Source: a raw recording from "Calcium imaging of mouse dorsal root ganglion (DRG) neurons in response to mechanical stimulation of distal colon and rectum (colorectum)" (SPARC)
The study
The authors keep dorsal root ganglia (DRGs) connected to the colorectum ex vivo, stimulate the gut mechanically and then chemically, and image the ganglia to find which neurons respond and where they lie.

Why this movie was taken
It is one of many recordings surveying ganglia, mice and stimuli, and was not chosen for what it shows. It films the L2 DRG of an 18-week male from the zymosan group. VGLUT2 sensory neurons express GCaMP6f (brighter when calcium rises); only a small share of a ganglion's neurons serve the colon. The stimulus, read from the file name, is probably graded distension (15 to 60 mmHg); onset times are not recorded. Top: widefield fluorescence, reduced in size. Bottom: the same field, aligned, showing each spot's rise over baseline relative to its surroundings (black none, white 8%), lightly smoothed; it hides field-wide changes, and focus shifts, movement or debris can light it up. Rings or crescents when tissue shifts are probably dust. 175 frames, 0 to 34.8 s, about 0.2 s apart (one in 12 kept, so brief events can be missed); the recorded frame rate does not fit the file. Scale unknown.

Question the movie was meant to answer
Do any neurons in this ganglion change their calcium signal during the recording, and if so where and when?

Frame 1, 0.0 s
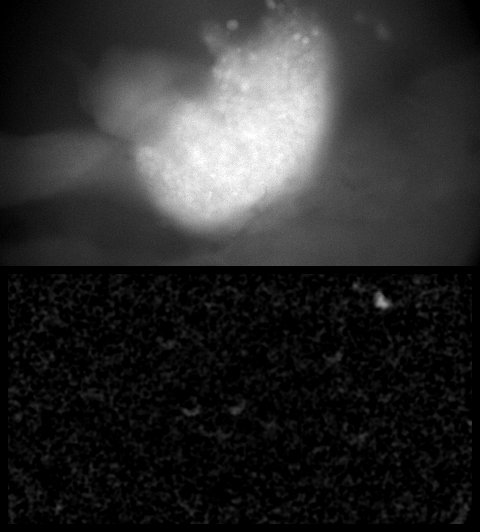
The L2 ganglion is a packed cluster of sensory neuron cell bodies, each sending one axon branch to the periphery and another to the spinal cord. Because the ganglion is still connected to the colorectum, stretching the gut wall should open mechanically gated channels in the endings of colonic afferents. Spikes then travel up the axons and, on reaching the soma, open voltage-gated calcium channels, so GCaMP6f brightens; graded distension, if that is the stimulus, would separate low- from high-threshold afferents. Zymosan, a yeast cell-wall preparation, is used in other work to sensitise such afferents. Only a few somata should respond, since most L2 neurons serve other targets.

At the start the ganglion appears quiet. Its neurons glow together as a bright, curved mass, with resting GCaMP6f from many overlapping depths blurring most somata; a few rounded, cell-like profiles stand out at one end, and a dimmer strand beside it is probably nerve or root. No soma rises convincingly above baseline: the strongest relative signal lies outside the ganglion on a faint, loose-looking patch, probably moving debris or tissue, and two weak crescents over the ganglion fit dust better than firing cells. Dense resting fluorescence could still hide a small response in a deep neuron.

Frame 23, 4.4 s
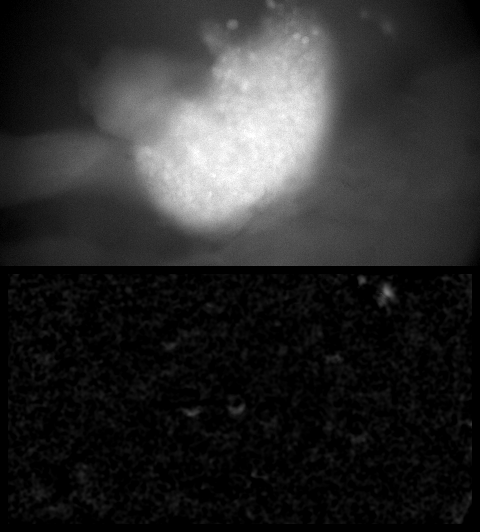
The L2 ganglion stays quiet over these 4.4 s: no soma within the packed mass brightens beyond the flicker between frames. GCaMP6f normally rises within a few hundred milliseconds of a spike burst and fades over roughly a second, so a neuron firing steadily during a held distension should stand out as a compact, cell-sized spot, and none does. Either the gut has not yet been stretched, or the colonic afferents here are below threshold, too deep to resolve, or firing so sparsely that their calcium rise is lost in their neighbours' resting glow.

The two crescents over the ganglion keep their places and shape with little change, which favours dust over calcium transients. The loose patch outside the ganglion shifts slightly in the fluorescence itself, and its relative signal shifts with it, supporting drifting debris or a loose tissue fragment rather than an active neuron.

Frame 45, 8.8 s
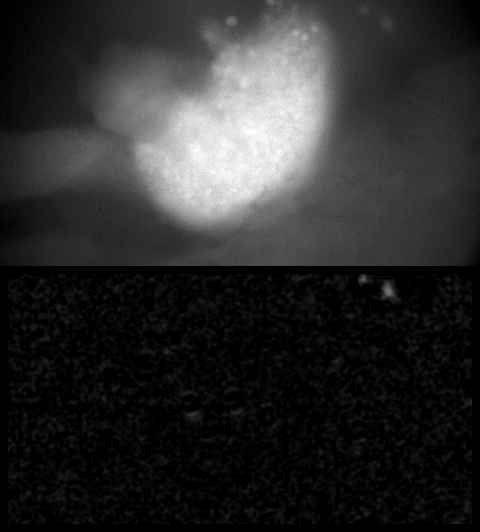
The L2 neurons still show no calcium response: no cell-sized spot inside the ganglion rises and holds above the flicker. What changes is the mechanical state of the preparation. The ganglion stays virtually still until about 7.6 s, then begins to move as a whole with its dim lobe and strand, most of the shift being complete by 8.4 s. That sudden start after seven still seconds is what a first pressure step would give if the stretched gut pulls on the attached nerve; a related preparation uses 5 s steps of 15, 30, 45 and 60 mmHg (PMC6513768). One movement cannot exclude a disturbance of the bath. If it is the lowest step, no colonic afferent visible here has been recruited within its first second.

The two crescents weaken as the tissue shifts, and faint arcs appear on their opposite sides, which strengthens the dust explanation. The loose patch outside the ganglion wavers in shape and brightness without a clear rise and decay, so it is still probably moving debris or tissue. Sparse firing in deep colonic afferents could still go unseen.

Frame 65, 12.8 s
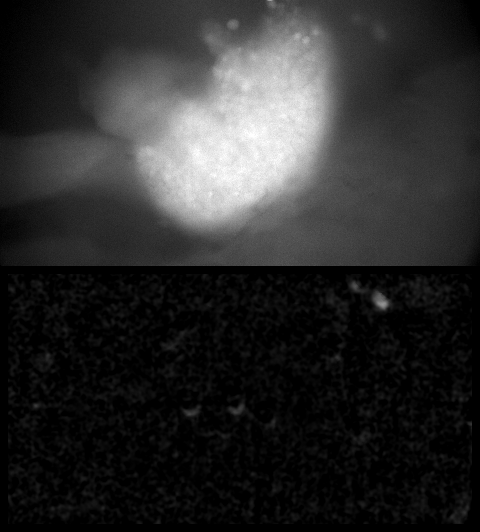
The L2 neurons remain without a detectable calcium response through 12.8 s: no soma inside the ganglion brightens and holds above the flicker. The ganglion's displacement reaches its greatest extent near 9.8 s, then reverses smoothly and is back at its starting place by 12.8 s, about five seconds after it began. That duration suits one pressure step. The gradual return, starting well before the end, suggests that the gut wall yields under a low load or that the pull on the nerve slackens; active contraction is a weaker guess, since a related preparation includes nifedipine, which suppresses colonic muscle (PMC6513768).

A faint smudge at the ganglion's outer edge disappears while the tissue is displaced and returns as it comes back, so it follows position rather than firing. The crescents likewise strengthen while their opposite arcs fade, as expected for fixed dust against shifting tissue. The loose patch returns farther than the ganglion and drifts sideways against it, so it is only loosely attached.

If this was a low-pressure step, any colonic afferents here are subthreshold, firing too sparsely or hidden by overlying glow.

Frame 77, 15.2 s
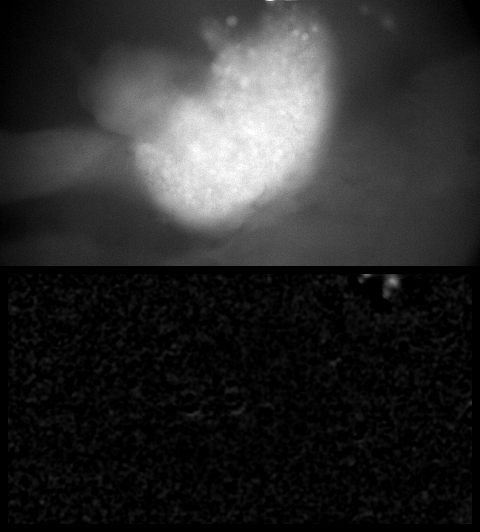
The L2 neurons still give no detectable calcium response: through 15.2 s no soma in the ganglion rises and holds above the flicker. The ganglion rests until about 14.0 s, then starts a second displacement in the same direction as the first, carrying its neighbouring lobe. It advances steadily rather than jumping, and is still moving at 15.2 s, by then about as far out as at 8.8 s. The two onsets lie about 6.4 s apart, with a rest between them, as two pressure steps would; two occurrences do not yet establish a schedule.

The faint smudge at the outer edge fades as this movement develops, again following position rather than calcium, and the dust crescents weaken much as they did at 8.8 s. The loose patch is displaced farther than the ganglion, and its signal moves with it, so it still behaves as loosely held tissue or debris. If the movement reflects gut stretch, it has recruited no colonic afferent visible here so far: in other preparations low-threshold muscular afferents respond even to the lowest step (PMC6513768), so none is likely to be clearly visible in this field.

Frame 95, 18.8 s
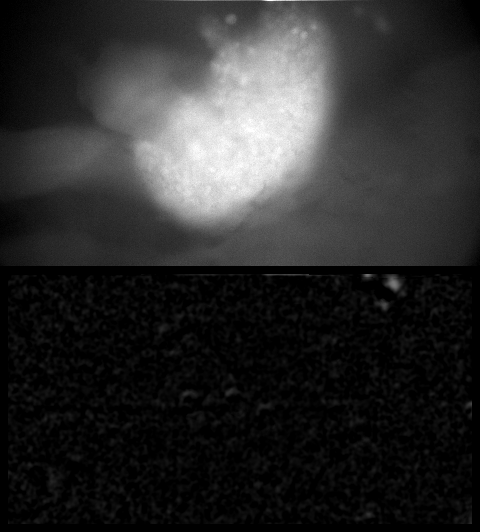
The L2 neurons still show no convincing calcium response while the ganglion is pulled further out. Its displacement keeps growing from 15.2 s, levels off near 17.6 s at about one and a half times the first excursion, and holds almost constant until it begins to fall at 18.8 s. A ramp followed by a plateau fits a gut wall that stretches and creeps under a held, somewhat higher pressure, transmitted through the attached nerve; slow settling in the bath would not be expected to follow a similar, smaller excursion so closely. Despite that sustained pull, no soma brightens.

The only new mark inside the ganglion is a weak smudge beside the two crescents, present from about 15.8 s and fainter by 18.8 s. It appears just as both crescents flip to their opposite sides and as faint marks light up far from any neuron, so shifting tissue behind fixed dust explains it better than a firing colonic afferent. The loose patch keeps wandering, changing shape and flaring near 17.6 s while the ganglion holds nearly still, as untethered tissue or debris would.

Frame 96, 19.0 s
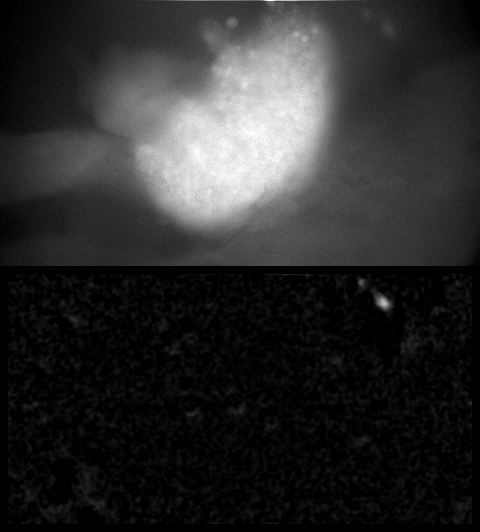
The L2 neurons give no calcium response as the ganglion abruptly springs back: between 18.8 and 19.0 s its somata, outline and neighbouring lobe all return about two thirds of the way toward their starting place. This ends an excursion that lasted nearly five seconds, from about 14.2 s. A slow rise, a held plateau and a sudden release are what a pressure step followed by valve opening would produce in tissue pulled through its nerve, and the snap back is too fast for colonic smooth muscle, which usually contracts and relaxes over seconds. If so, no visible afferent tracked the step while it was held, and any off-response to its end could still appear in the next few frames.

Both crescents flip back to their opposite sides and the weak smudge beside them is lost, which strengthens the reading that these marks are dust rather than calcium. The loose patch moves in the same direction but somewhat farther, as weakly tethered tissue would.

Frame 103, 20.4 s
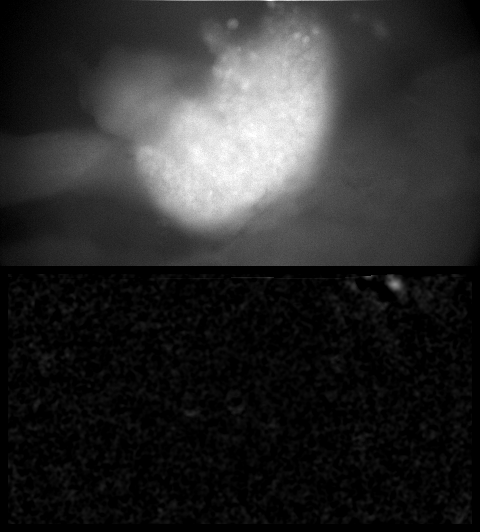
The L2 neurons still show no calcium response. If a pressure step ended at 19.0 s, its release was followed by more than a second in which no soma brightened, so there is no detectable off-response. The ganglion completes its return by about 19.2 s and then rests, almost exactly where it began, through 20.4 s. This is the unloaded state between stretches, and the neurons are as quiet in it as they were under the pull.

Two faint smudges, one at the ganglion's outer edge and one beyond it, stay weak until 20.2 s and fade together at 20.4 s, along with the dust crescents. The tissue has not measurably moved at that moment; marks on dust and neurons alike dim at once, so the smoothing of the relative signal in time is a likelier cause than calcium falling in cells. The loose patch wobbles slightly while the ganglion is still. Its relative signal moves much more than the patch itself, so that jump says nothing about activity.

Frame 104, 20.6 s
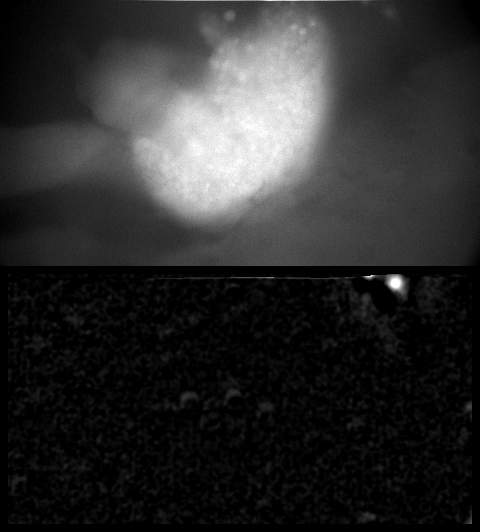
The L2 neurons show no calcium response yet, but the ganglion is displaced abruptly, within one 0.2 s interval, farther than the whole previous excursion and in the same direction. Its somata, outline, neighbouring lobe and strand all move together. The onset comes about 6.4 s after the last one, which itself followed the first by about 6.4 s, and each excursion is larger than the one before. Drift or irregular bath flow would not keep such a schedule, so these are very probably ascending steps of gut distension pulling on the nerve, this being the third. The movement therefore dates the stimulus even though the recording does not.

Any afferent the step recruits could brighten only in the next frames. Both crescents flip sides again, and a weak smudge reappears beside them; its return with the flip, along with marks at the field's edge, points to fixed dust rather than a recurrently firing afferent. The loose patch slides outward too, and its relative signal brightens strongly although the patch itself does not clearly brighten, as expected when it moves over a previously darker place.

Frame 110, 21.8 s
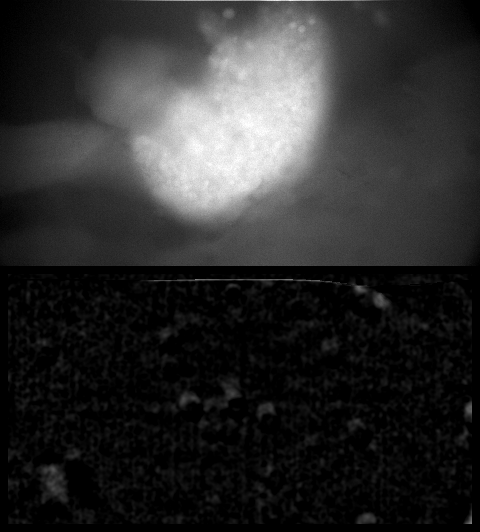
The L2 neurons still show no detectable calcium response more than a second after the distension step that probably began at 20.6 s: no soma in the ganglion rises and holds apart from marks that track its movement. An afferent with a threshold below this pressure should have started firing by now. The ganglion meanwhile creeps further the same way, by about a quarter more than the initial jump, carrying its lobe and strand, as it would if the gut wall slowly yields under a held pressure.

As it moves, both crescents strengthen, and the smudge beside them becomes a third crescent with its own dark side, firmly supporting dust. A broad patch that appears at 21.4 s lies outside the ganglion, beside a dark gap, following faint streaks along the strand's border; shifting out-of-focus tissue or debris probably explains it. After 21.4 s the strong relative signal of the loose patch collapses while the ganglion only creeps, confirming that the flare came from its position.

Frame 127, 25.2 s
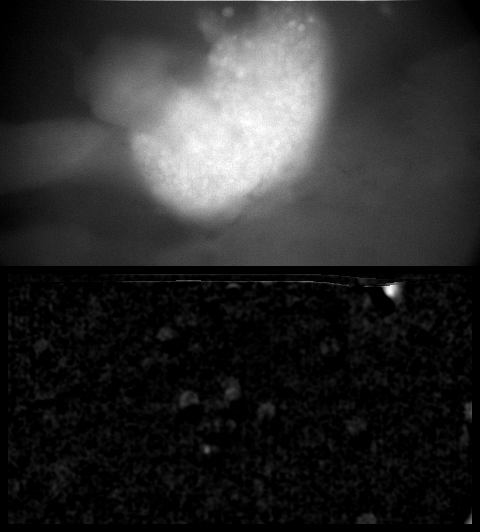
One L2 neuron now appears to respond, the first good candidate in this recording. A compact, roughly soma-sized spot in the lower part of the ganglion is faint at 24.6 s, rises sharply by 24.8 s to about 3% above its surroundings, and holds to 25.2 s. A spike burst driving calcium into a single soma would look like this. Unlike the crescents the spot has no dark partner, and it appears while the ganglion lies still: the displacement creeps until about 23 s, then stays constant to 25.2 s, so movement cannot have produced it.

The timing argues against a simple stretch response. The neuron brightens about four seconds after the distension step probably began, rather than at its onset, so it may be firing spontaneously, or be driven only late as the gut wall yields. The neighbouring neurons stay quiet, and the dust marks persist. The loose patch flares strongest at 25.0 to 25.2 s beside a dark gap as it is displaced, so it still reports motion. The broad patch outside the ganglion is gone by 22.4 s and returns only faintly, as shifting debris might.

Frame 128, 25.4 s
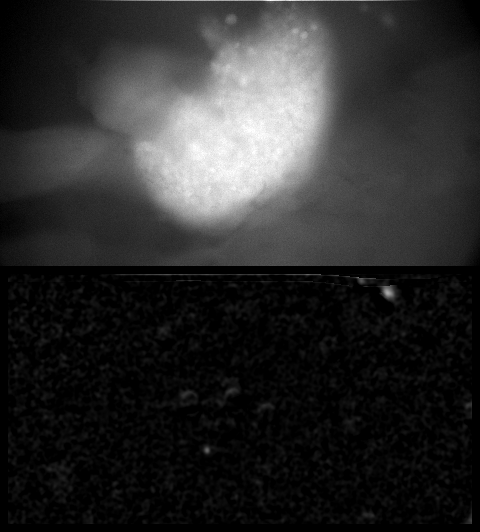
The candidate L2 neuron stays active-looking through an abrupt tissue release, which strengthens the case that its signal is calcium. Within 0.2 s the whole ganglion springs more than halfway back toward its starting place, carrying its neighbouring lobe and strand, yet the compact spot keeps its place relative to the ganglion at similar strength. It therefore travels with the tissue, as a soma would. The dust crescents instead thin to faint arcs, and the broader faint marks mostly fade. A single persistent soma among quiet neighbours fits one neuron firing, but nothing here shows that it serves the colon.

The release comes nearly five seconds after the jump at 20.6 s, as the end of a held distension step would. The soma was already bright before it, so this is not an off-response, and its brightness does not drop at once when the stretch is removed. Calcium would outlast the spikes briefly in either case, so the next second matters more than this frame. The loose patch shifts back with the ganglion, and its flare weakens as its dark gap shrinks, so it still reports motion.

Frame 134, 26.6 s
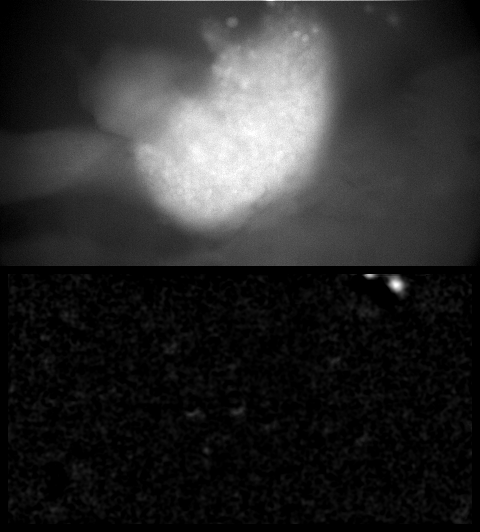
The candidate L2 neuron's signal now declines, as it would once a spike burst had ended and calcium was being cleared from the soma. It holds at 25.6 s, drops by 25.8 s and stays at roughly half its peak or less through 26.6 s, with no dark partner beside it. The fall spreads over a second or more, as calcium clearance can, while the tissue only eases slowly toward rest and does not measurably lose sharpness, so defocus is an unlikely cause. In a separate recording of this same field during mucosal shear, the same soma brightens three times for two to three seconds, twice while the ganglion is still. Spontaneous bursting therefore explains it better than distension.

A second soma-sized mark may be starting. It is faint from 26.2 s, beside the ganglion's notch, above one of the crescents but clear of it, in a place with no mark when the tissue last lay near rest at 19.4 to 20.4 s. The step has already been released, so stretch does not obviously drive it. The dust crescents flip sides by 26.0 s, and the loose patch flares again by 26.6 s beside a dark gap, still reporting motion.

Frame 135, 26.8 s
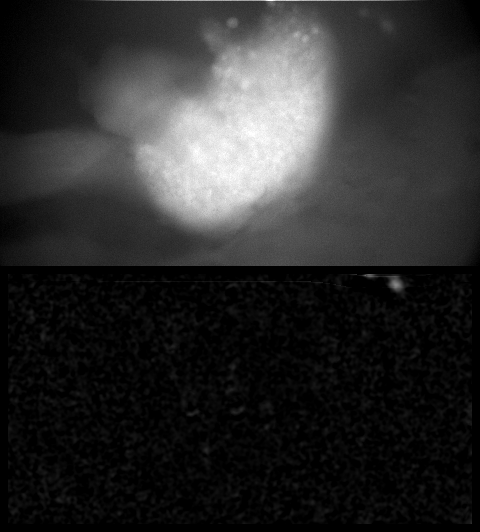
The candidate L2 neuron in the lower ganglion does not fire again; its calcium continues to decay, now to about a third of the peak. The ganglion barely moves in this frame, easing a little further toward rest, so the decline owes little to movement. A slow tail after a brief burst is what clearance from a soma would leave.

The fainter soma-sized mark beside the notch is still present at about the strength it had at 26.6 s. It is weak, close to the flicker of single frames, but it has now lasted about half a second in one place while the tissue is almost still, so a second neuron beginning to fire is possible. No stretch is being applied if the release at 25.4 s ended the step.

The two crescents thin without changing sides, and the faint outer-edge mark fades while the smudge beside the crescents returns weakly. These marks change together, as dust and borders would. The loose patch's flare drops within 0.2 s, so it still does not behave as an active cell.

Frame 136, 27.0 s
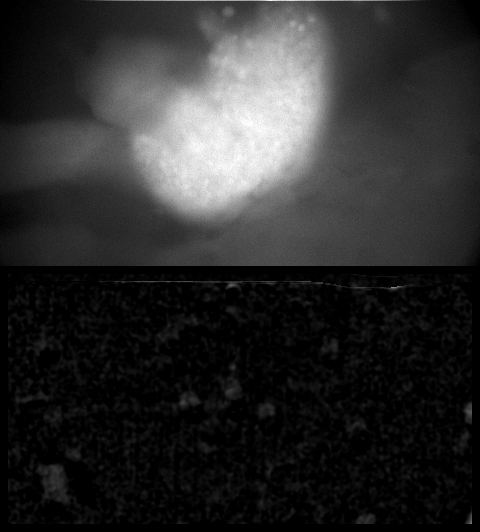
The whole ganglion is jerked outward within 0.2 s, by far more than at any earlier onset, with its lobe and strand. It comes 6.4 s after the jump at 20.6 s, keeping the interval of the previous onsets, so it is very probably the fourth and strongest distension step. Many somata blur, through motion or a change of depth. Any afferent with a high threshold could brighten only in the next frames.

One compact spot deserves separate notice. The soma-sized mark beside the notch, already faint at 26.2 s, is now slightly clearer and has kept its place relative to the ganglion through the jerk, so it travels with the tissue. Because it began before the stretch, the step cannot have started it.

The other spots that light up should not be counted as a recruited group of neurons. Both crescents swell into blobs on their opposite sides, the smudge beside them strengthens, and similar marks appear well outside the ganglion, as dust against shifted tissue would. The lower candidate soma has nearly faded to baseline. The loose patch moves with the ganglion, and its flare is cut off at the field's edge.

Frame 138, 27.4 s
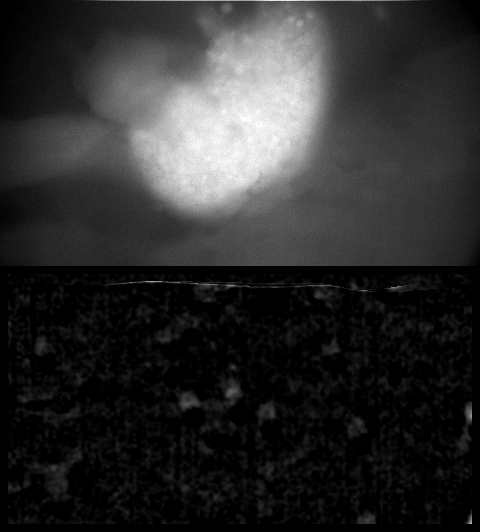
The L2 neuron beside the notch stays brighter during the first 0.4 s of the probable fourth distension step, at about 2% above its surroundings, while its neighbours show no new response. The ganglion advances in every frame to 27.4 s, carrying its lobe, so the gut is probably still stretching under the new pressure. A firing soma should hold its place in the moving tissue, and this compact spot does, without a dark partner. It was present before the step, however, so a contribution from stretch would have to show as a further rise.

The larger spots over the ganglion strengthen with the movement, but the two former crescents now carry clear dark partners on the same side. One coincides with a dim blotch in the fluorescence itself, as a fixed speck shading the tissue would. Similar marks beyond the ganglion grow in step, so these are not recruited afferents. The broad patch outside the ganglion holds at 27.2 s, then fades with the larger shift, again following position. The earlier lower candidate shows no renewed firing.

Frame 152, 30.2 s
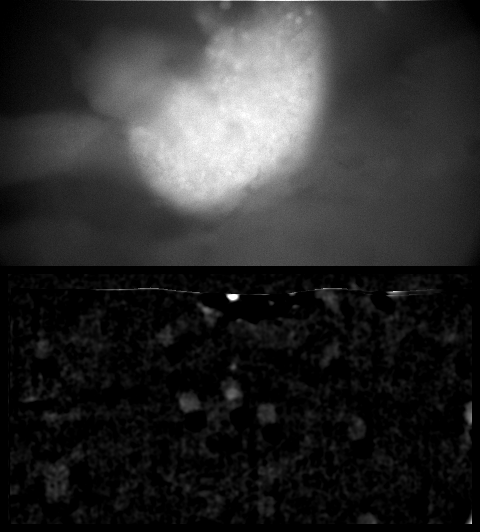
The L2 neuron beside the notch sustains a calcium rise through this interval, climbing slowly to about 2.5% above its surroundings by 29 s and holding to 30.2 s. The spot is compact and soma-sized, has no dark partner, and stays in place in tissue that creeps further outward until about 30 s. A plateau of this length suits steady firing and overlaps the probable fourth distension step. It is a possible high-threshold colonic afferent, but its rise began before the step, so spontaneous discharge is at least as likely. No other soma in the packed mass follows it.

The strongest relative signal sits at the ganglion's end, on a rounded, cell-like profile next to the field's border. It arises as movement carries the profile against the border, amid a broad dark zone, and the profile does not brighten in the fluorescence, so an edge effect is likelier than firing. The earlier lower candidate stays quiet. The larger marks over the ganglion hold steady with dark partners, as dust would. The broad patch outside now looks ring-like, so dust may explain it better than shifting debris.

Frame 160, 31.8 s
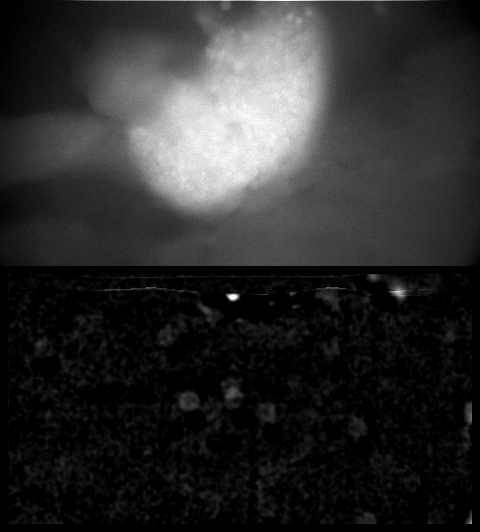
The calcium rise in the L2 neuron beside the notch ends: it holds to about 31.0 s, then falls to less than half by 31.4 to 31.8 s. The ganglion's position is almost constant until 31.6 s, moving only slightly by 31.8 s, so the fall is unlikely to come from movement; neither do the dust marks beside it change enough to explain it. Firing that slows while the gut is still held stretched could be adaptation in an afferent, or simply the end of a spontaneous burst. Having begun about a second before the step, the episode fits its timing poorly. No newly active soma appears, and the lower candidate stays quiet.

The profile at the ganglion's end keeps the same strength and shape, pinned to the field's border, as an edge effect would. The dust marks soften slightly in place at 31.8 s.

The loose patch flares along the border at 30.8 to 31.2 s, weakens, then slides back into view at 31.8 s, again reporting its own motion. The ring-like patch below the strand fades by 30.8 s while the ganglion barely moves, which weakens the fixed-dust explanation I gave it at 30.2 s; drifting debris is possible again.

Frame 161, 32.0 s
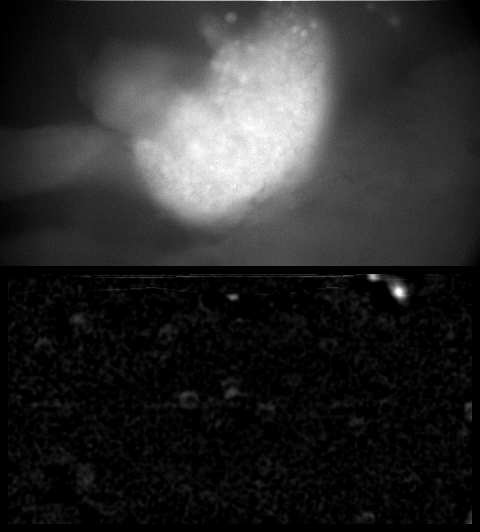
The whole ganglion springs back within 0.2 s, reversing about two thirds of the displacement built up since 27.0 s, with its lobe and strand. The hold lasted nearly five seconds, so this is very probably the release of the fourth distension step; colonic muscle would relax more slowly. No L2 neuron brightens at the release, so there is no immediate off-response. The soma beside the notch is already down to a weak remainder and does not drop further with the release, which again separates its decline from the end of the stretch.

The profile at the ganglion's end moves clear of the field's border and is now fully visible, yet its relative signal falls sharply. That strongly supports the edge effect over sustained discharge. The marks over the ganglion thin to faint rings and lose their dark partners, as dust would when tissue nears its baseline position. The loose patch comes further into view, and its flare still follows position.

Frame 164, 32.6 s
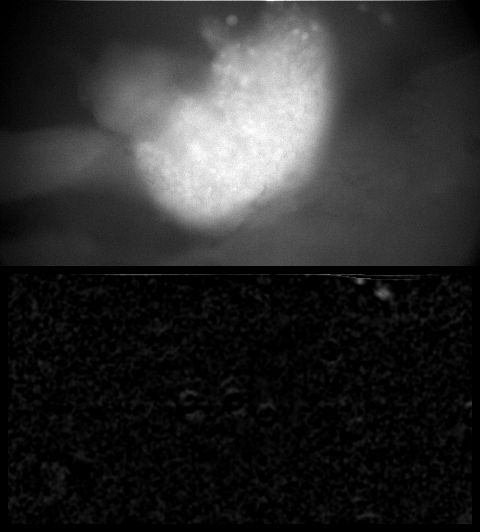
The L2 neurons show no new calcium response in the 0.6 s after the quick release at 32.0 s. The ganglion and its lobe creep slightly further back toward the starting position, as the stretched gut and nerve would while they recoil after the pressure is removed. No off-response has appeared, although a slow one could still follow. The soma beside the notch fades further toward its resting level, as clearance of its last calcium would produce, and the lower candidate stays quiet.

The rounded profile at the ganglion's end loses its remaining relative signal by 32.2 s, yet stays plainly visible in the fluorescence. A soma ending several seconds of firing should clear calcium more gradually, so this all but settles the edge effect over sustained discharge.

The dust marks shrink to thin arcs and faint rings. The loose patch drifts toward the ganglion and its flare drops sharply, mostly by 32.4 s, again tracking its position rather than activity.

